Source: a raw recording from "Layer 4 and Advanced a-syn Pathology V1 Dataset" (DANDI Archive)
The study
Alpha-synuclein preformed fibrils, which seed Lewy-like aggregates, were injected into mouse primary visual cortex (V1). Neuronal calcium was then imaged in vivo, in layer 4 (Scnn1a-Cre:GCaMP8s mice, 3-6 months after injection) and at advanced pathology (Thy1-jRGECO1a mice, 11-13 months).

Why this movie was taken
It is one of many runs in the collection, a spontaneous activity run from live mouse 1805 (Scnn1a-Cre:GCaMP8s), 3 months after injection, 300 µm deep in V1. The file does not say whether this mouse got fibrils or was a control. Two-photon imaging; GCaMP8s, mainly in layer 4 excitatory neurons, brightens when they fire and does not label aggregates. Left: fluorescence, fixed contrast. Right: same field, dF/F against each pixel's 30th percentile in this clip, black 0% to white +109%; fine speckle is noise, embossed edges are tissue motion. The clip is 59.6 s, 150 frames about 0.4 s apart, each averaging 4 raw frames (10 Hz), from raw frames 840-1439 of 3000. Averaging blurs fast events. Frames were rigidly aligned (largest shift 2 px), downsized and smoothed; bleaching is uncorrected. No spatial scale; the picture may be rotated or mirrored. The excerpt was not chosen for its content.

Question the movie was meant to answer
Without a listed stimulus, which labelled cells change in brightness, when, and how are any changes distributed across the field and in time?

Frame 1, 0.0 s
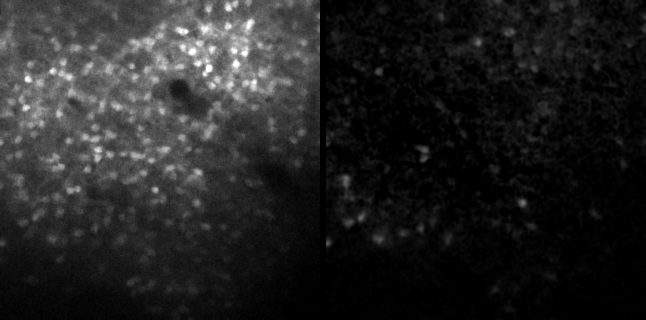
Layer 4 excitatory neurons in this patch of V1 are mostly near their quiet level, with only a scattered few showing raised calcium. These cells normally receive visual input from the thalamus and pass it to other cortical neurons, while recurrent synapses, inhibition and brain state shape their firing even without a listed stimulus. Spikes open voltage-gated calcium channels; the calcium binds GCaMP8s, which brightens, then fades as the cell clears the ion.

The fluorescence shows dozens of packed somata in a hazy glow, probably dendrites, axons and out-of-focus cells. The dark, unlabelled gaps are probably blood vessels or their shadows. Resting brightness also reflects expression and optical access, so the brightest somata need not be the most active, and the dim zone need not be silent.

Against each pixel's own baseline, a close pair of cells, a loose group in the dimmer part of the labelled population and a few isolated somata are modestly elevated. They could be firing now or still clearing calcium from earlier spikes; one frame cannot tell. The run tests whether such activity stays sparse or recruits cells together. Fibril seeding could alter excitability, but this mouse's treatment is unknown and GCaMP8s cannot reveal aggregates.

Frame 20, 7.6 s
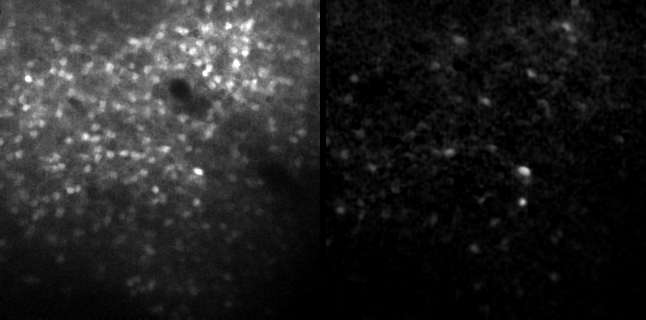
Activity stays sparse, with different layer 4 neurons active at different moments. One soma beside the dim zone is elevated in every frame. GCaMP8s fluorescence halves in about 0.2 s in mouse brain [PMC10060165], so this cell is probably firing repeatedly rather than clearing one earlier burst. Its neighbour joins late, jumping at 6.4 s and now brightest. That could reflect shared input or a synaptic link, but one staggered pairing may be chance. The close pair seen at the start is back near baseline by 1.2 s, and the loose group fades over several seconds.

From about 2 s the haze between somata builds across the densely labelled region, peaks at 3.6 to 4.0 s and has collapsed by 4.4 s. Most somata stay dark within it, but one at the field's edge jumps at 2.8 s to the strongest signal of this interval and decays as the haze goes. This fits a brief shared rise in calcium in dendrites and axons, perhaps from common input or a change in brain state, which drove few of these cells strongly. Slight movement in depth could contribute.

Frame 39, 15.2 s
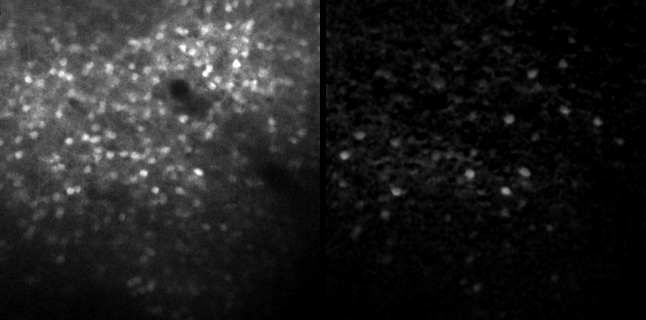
Layer 4 activity passes from one small set of neurons to another, with no field-wide recruitment. The late-joining soma beside the dim zone stays elevated, sagging to about 35% above baseline at 12.4 to 12.8 s and jumping to about 85% at 13.2 s, as expected if firing resumes before its calcium clears. Its partner, the cell earlier called persistent, weakens to a low level by 11.6 s, but the two now rise and fall largely together, both recovering to a peak at 9.2 s. Shared input fits this.

A soma nearby rises by 8.0 s and remains elevated to 15.2 s, again suggesting repeated spiking. At 8.8 to 9.2 s several others in the same area strengthen, and so does a distant soma in the dense region, the strongest of this interval, so this small co-activation is not confined to neighbours. Most of the neighbours fade by 11.2 s while the distant cell lingers. A second set follows from 12.4 s: another soma in the area, and one across the dim zone that is brightest at 13.2 s. The faint haze at 12.4 to 13.2 s and later texture coincide with tissue motion, so they are weak evidence of population activity.

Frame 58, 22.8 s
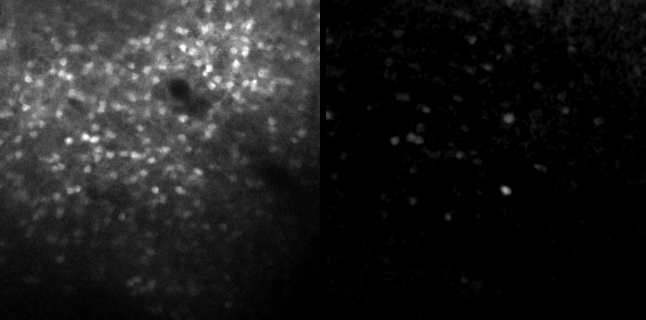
Several scattered layer 4 neurons now fire more strongly within less than a second, the clearest co-activation so far, though still only a handful of cells. Three widely spaced somata jump at 16.8 s; by 17.2 s the soma beside the large dark gap and another deeper in the labelled region have followed. Another soma at the margin of the dense region joins at 18.4 s.

The first somata rise while the diffuse signal is no higher than usual, and it exceeds that level only slightly at 17.2 to 18.4 s. A shared input or an arousal change, perhaps linked to movement, could have recruited selected cells, but a broad rise in dendrites and axons did not precede them. Tissue motion is visible then and weakens the haze as evidence; it cannot readily explain such strong, compact somatic rises.

The cells then separate. Most fade from 19.2 s onward, while the deeper soma drops to a low level by 20.4 s and is strong again by 21.2 s, indicating a fresh burst of its own. By 22.8 s activity is sparse again, with that cell still the most active.

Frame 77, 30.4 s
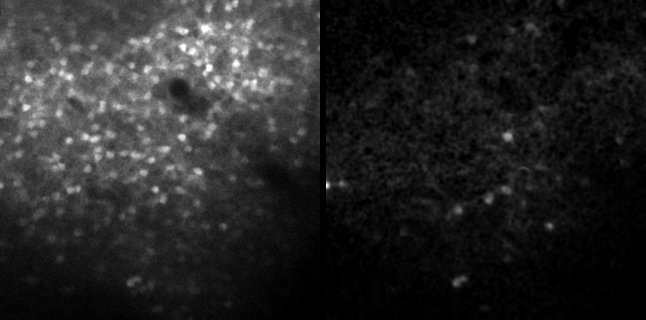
Layer 4 firing keeps changing hands among small groups of neurons, and the diffuse signal rises and falls largely separately from the somata. The soma beside the large dark gap and several others fire at 23.2 to 23.6 s with the haze near its usual level, so these cells can fire without a broad rise in surrounding dendrites and axons.

The field then dims in short dips, at 24.0 to 24.4, 27.2 to 27.6, 28.8 and 29.6 s, the deepest 18% below the usual level at 27.6 s. The vessel shadow dims by about the same fraction, so much of this is out-of-focus light. The dips could be lulls in network activity, but a brief change in focus or brightness is also possible, and they make active cells look weaker.

The deeper soma fades from 22.8 s. Another, far from it in the dense region, rises by 25.2 s, stays up through 28.4 s and then declines, probably through repeated spiking. By 28.4 s a close neighbour of the gap-side soma has taken over as that cell quiets. From 29.2 s a soma at the field's edge rises strongly, and a close pair in the sparse zone brightens more weakly. Haze spreads across the dense region at 30.4 s with few strongly active somata; shared subthreshold drive or incoming axonal activity could explain this.

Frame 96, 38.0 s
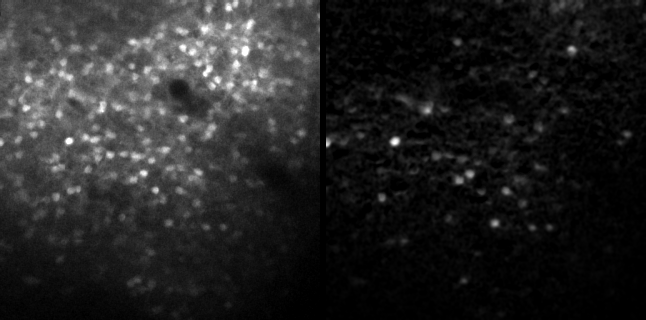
A tight knot of layer 4 neurons fires together and its members then diverge, the clearest local co-activation so far. By 31.6 s, three neighbouring somata are strongly raised, just as the haze seen at 30.4 s has largely gone. A distant soma, the one that was strongest at 9.2 s, rises within the same 0.4 s, so the common drive is probably not purely local. Shared thalamic or recurrent input could recruit such cells. One of the three stays very bright through 35.6 s and dims by 38.0 s, probably reflecting sustained spiking, while its partners weaken much sooner.

Other cells follow different schedules. Several in the dense region beyond the dark gap rise briefly at 32.0 to 32.8 s. At 34.0 s two more somata, well apart, jump in the same frame; the brighter one, only faintly raised before, is still strong at 38.0 s. The sparse-zone pair fades gradually after 34.4 s. This favours small, shifting groups over a field-wide burst.

At 38.0 s, a streak extends from another active soma. It may be calcium in a dendrite, perhaps from backpropagating spikes, but one frame with tissue motion cannot establish that.

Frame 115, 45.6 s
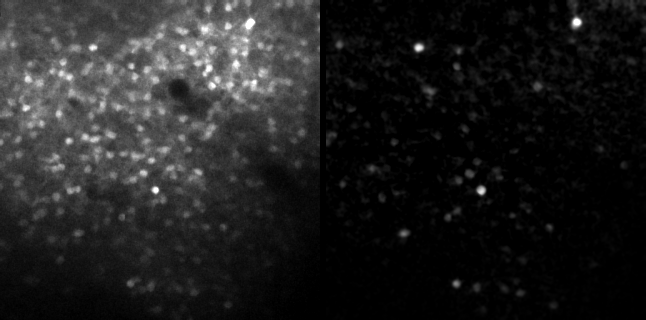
Layer 4 activity moves into the sparse zone, then three widely separated neurons become strongly active. The brightest soma at 38.0 s weakens by 39.2 s but lingers at a lower level through 44.4 s, more slowly than GCaMP8s alone should fade, so it probably still fires occasionally.

By 41.6 s a soma in the dense region has risen sharply; it stays high at 43.2 s and then declines. Two sparse-zone cells, moderately raised at 41.6 s, are strong by 42.4 to 43.2 s, when haze also spreads. They remain active at 44.4 s after the haze has gone, so any shared drive was brief while these cells probably kept spiking.

Three distant somata then jump nearly together: two begin at 44.8 s, and the third leaps at 45.2 s as a short field-wide haze appears, gone again by 45.6 s. Two rises began before the haze, so it did not start the group, but their shared timing fits common input that reaches only a few cells better than local spread. Chance overlap remains possible.

The streak at 38.0 s becomes a diffuse patch that fades together with its soma, both weak by 39.2 s. That fits a process of the same cell, although an out-of-focus cell remains possible.

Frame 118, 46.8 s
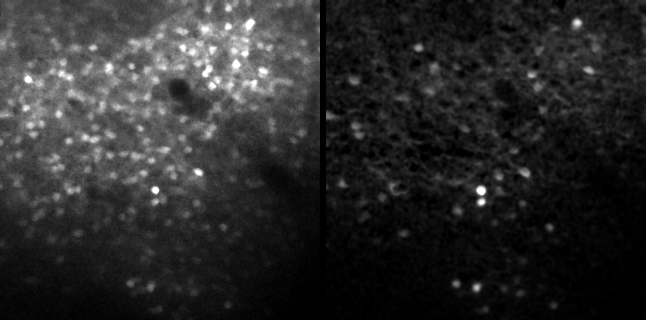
Layer 4 moves from isolated firing toward a broader, weak activation in which a few more neurons are recruited. The three distant somata diverge: one has dropped clearly by 46.4 s, as expected when a burst ends, another is still bright and declines only slowly, while the one near the sparse zone strengthens and stays high, probably still spiking. Its immediate neighbour is quiet at 45.6 s, half raised at 46.0 s and strong by 46.4 s, well after its partner became active. A synaptic link or shared input could explain this, but one pairing cannot separate them.

From 46.0 s the haze builds through the dense region, leaving many somata as dark spots within it. This fits rising calcium in dendrites and axons that brings only some cells to threshold, including several beyond the large dark gap and one at the dense-region margin, still climbing at 46.8 s. This longer rise follows the brief haze of 45.2 s and comes after the three somata were already active, so it did not start their firing. Motion texture again makes it weaker evidence than the compact somatic rises.

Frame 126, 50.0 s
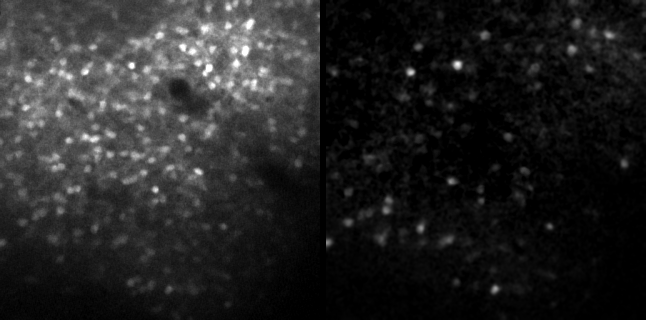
The broad, weak activation peaks and then ends, and layer 4 firing passes to a different scattered set of neurons. The neighbouring pair near the sparse zone declines together from about 47.6 s and is close to baseline by 50.0 s. Their staggered start but shared decline fits a common drive being withdrawn at least as well as one cell driving the other.

Beyond the large dark gap, one soma is strong at 48.0 to 48.4 s while another builds more slowly and stays bright to 48.8 s; both are faint by 49.6 s. Diffuse signal is strongest there and, at 48.8 s, reaches its highest level so far across the field, about 13% above usual. In layer 2/3 of V1, neuropil fluctuations stay coherent over at least 200 µm [PMC5519560], so dendritic and axonal calcium could rise this broadly, although tissue motion makes it uncertain here.

From 48.8 s, other neurons take over: several along the dense region's border with the sparse zone, closely matching the loose group active at 0.0 s, and, across the gap, two separated somata, the second strongest at 50.0 s. They stay active as the haze clears, so their firing does not require broad activation, though shared input to selected cells remains possible.

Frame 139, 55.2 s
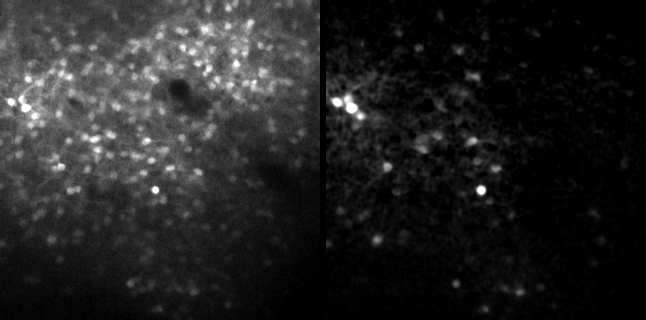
Layer 4 activity falls to one of its quietest levels, comparable with 27 to 30 s, then builds into a strong local co-activation. By 51.6 s the scattered set has mostly faded and the diffuse signal drops about 16%. Quiet somata keep their contrast, so the loss is probably in dendrites, axons or out-of-focus cells rather than a dimmer image. One soma inside the dense region and one at its margin fire strongly from 50.8 to 51.2 s, when faint lines run from both, probably processes carrying calcium, and they outlast the drop. As they weaken, the soma near the sparse-zone border that fired at 45 to 49 s becomes active again at 52.4 s and stays bright through 55.2 s, probably spiking repeatedly.

A tight cluster at the edge of the field is modestly raised at 52.4 to 52.8 s. One member jumps by 54.4 s, and about four are intensely active by 55.2 s. This stepwise recruitment fits shared input amplified by recurrent excitation, though neither is shown.

Fine processes brighten beside the cluster, and the haze spreads on that side of the dark gap while the far side stays quiet. Here the diffuse signal probably includes real calcium in dendrites or axons. Many somata remain dark within it, so firing is still selective; such a burst alone does not indicate pathology.

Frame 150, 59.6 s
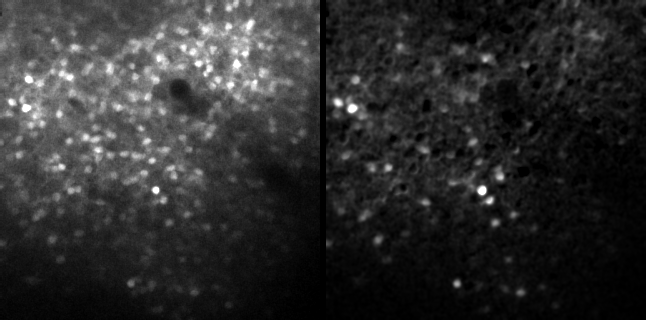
The local burst peaks and breaks up, leaving a few layer 4 neurons firing persistently. The edge cluster is strongest at 56.0 s; two members have dimmed clearly by 58.0 s while the other two stay at or near the top of the displayed range to 59.6 s, far longer than GCaMP8s decay, so these probably keep spiking. Shared drive may have started the burst, but each cell's own input or excitability seems to set its duration.

Two separated somata, already raised at 55.2 s, surge at 56.0 s. One brightens together with a thin process that fades by 57.6 s, probably a dendrite carrying spike-related calcium; the other holds to 58.8 s, then declines. The soma near the sparse-zone border remains active throughout, and by 58.8 to 59.2 s it is joined by an adjacent cell, not the neighbour that followed it at 46.0 s.

Haze subsides after 56.0 s and returns from 58.8 s, now reaching beyond the dark gap. Few somata there respond, and quiet somata gain little contrast, so this could be weak shared drive in dendrites and axons or, given the motion texture, displacement. Strong firing remains selective to the end, although more cells are moderately raised from 56 s than in most of the run.

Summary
Layer 4 excitatory neurons normally relay thalamic input to other cortical cells, with recurrent excitation and inhibition selecting which of them spike. Spikes let in calcium, which GCaMP8s reports. Here most labelled neurons stayed near baseline while small, changing sets fired, and some of the same cells came back: of 79 somata that became clearly active, 22 did so more than once. A few cells rose together at 9.2 s, several scattered cells at 16.8 to 17.2 s, a tight trio plus a distant cell at 31.6 s, and three distant cells at 44.8 to 45.2 s. A broad, weak rise followed from 46.0 s, peaking at 48.8 s and bringing only some cells to strong activity. The field was quiet at 27 to 30 s and again near 51.6 s, then about four neighbours at its edge fired intensely, peaking at 56.0 s. Two soon dimmed; two stayed bright to the end, probably still spiking. Diffuse signal, probably dendrites, axons and out-of-focus cells, rose and dipped several times, often with few somata. Shared input or brain state could explain the joint rises, but neither was measured.

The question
The movie answers this partly. Without a listed stimulus, scattered somata brighten throughout, in both dense and sparse zones, mostly at different times. The active sets at 38.0, 50.0 and 59.6 s share almost no cells, while the few active at 22.8 s partly return at 38.0 s. Co-activation is brief and selective, clearest at 16.8 to 17.2, 31.6 and 54.4 to 56.0 s; no frame shows most cells firing strongly together. Diffuse rises, as at 46.0 to 48.8 and 59.6 s, are less certain because of tissue motion. Averaging blurs spike timing, the 30th-percentile baseline can hide steady activity, dips below it show as black, and one minute cannot establish rates. The movie cannot show causes or any effect of fibrils.

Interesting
1. A loose group of neurons near the sparse zone, raised at 0.0 s, appears again from 48.8 s and peaks at 49.6 s in closely matching positions (pattern correlation about 0.7), but is largely quiet at 22.8 and 38.0 s. This could be a recurring ensemble. Confidence is moderate: the rest of the dense region shows no matching return at 48 to 50 s, which argues against a field-wide depth shift, though a local one during the motion then is not excluded. Test: trace these cells through all 3000 frames against shuffled timing, with a structural marker to track depth.

2. Diffuse signal and somatic firing separate: two cells stay strong at 51.6 s as the haze drops about 16%, while many somata stay dark within haze at 48.8 and 59.6 s. Quiet somata change contrast less than half as much as the haze, as expected if neuropil or out-of-focus light changes rather than overall brightness. Weak shared or incoming axonal drive could explain this. Confidence is moderate; the dips at 24 to 30 s are less clear. Test: record pupil and running, and image axons and soma-targeted GCaMP separately.

3. Edge-cluster neighbours all become strong between 54.4 and 55.2 s but stop at different times. Intrinsic excitability or inhibition might set burst duration. The divergence is clear, although the brightest cells sit at the top of the displayed range; its cause is speculative. Test: stimulate single cells holographically during full-rate imaging, with targeted electrical recordings.

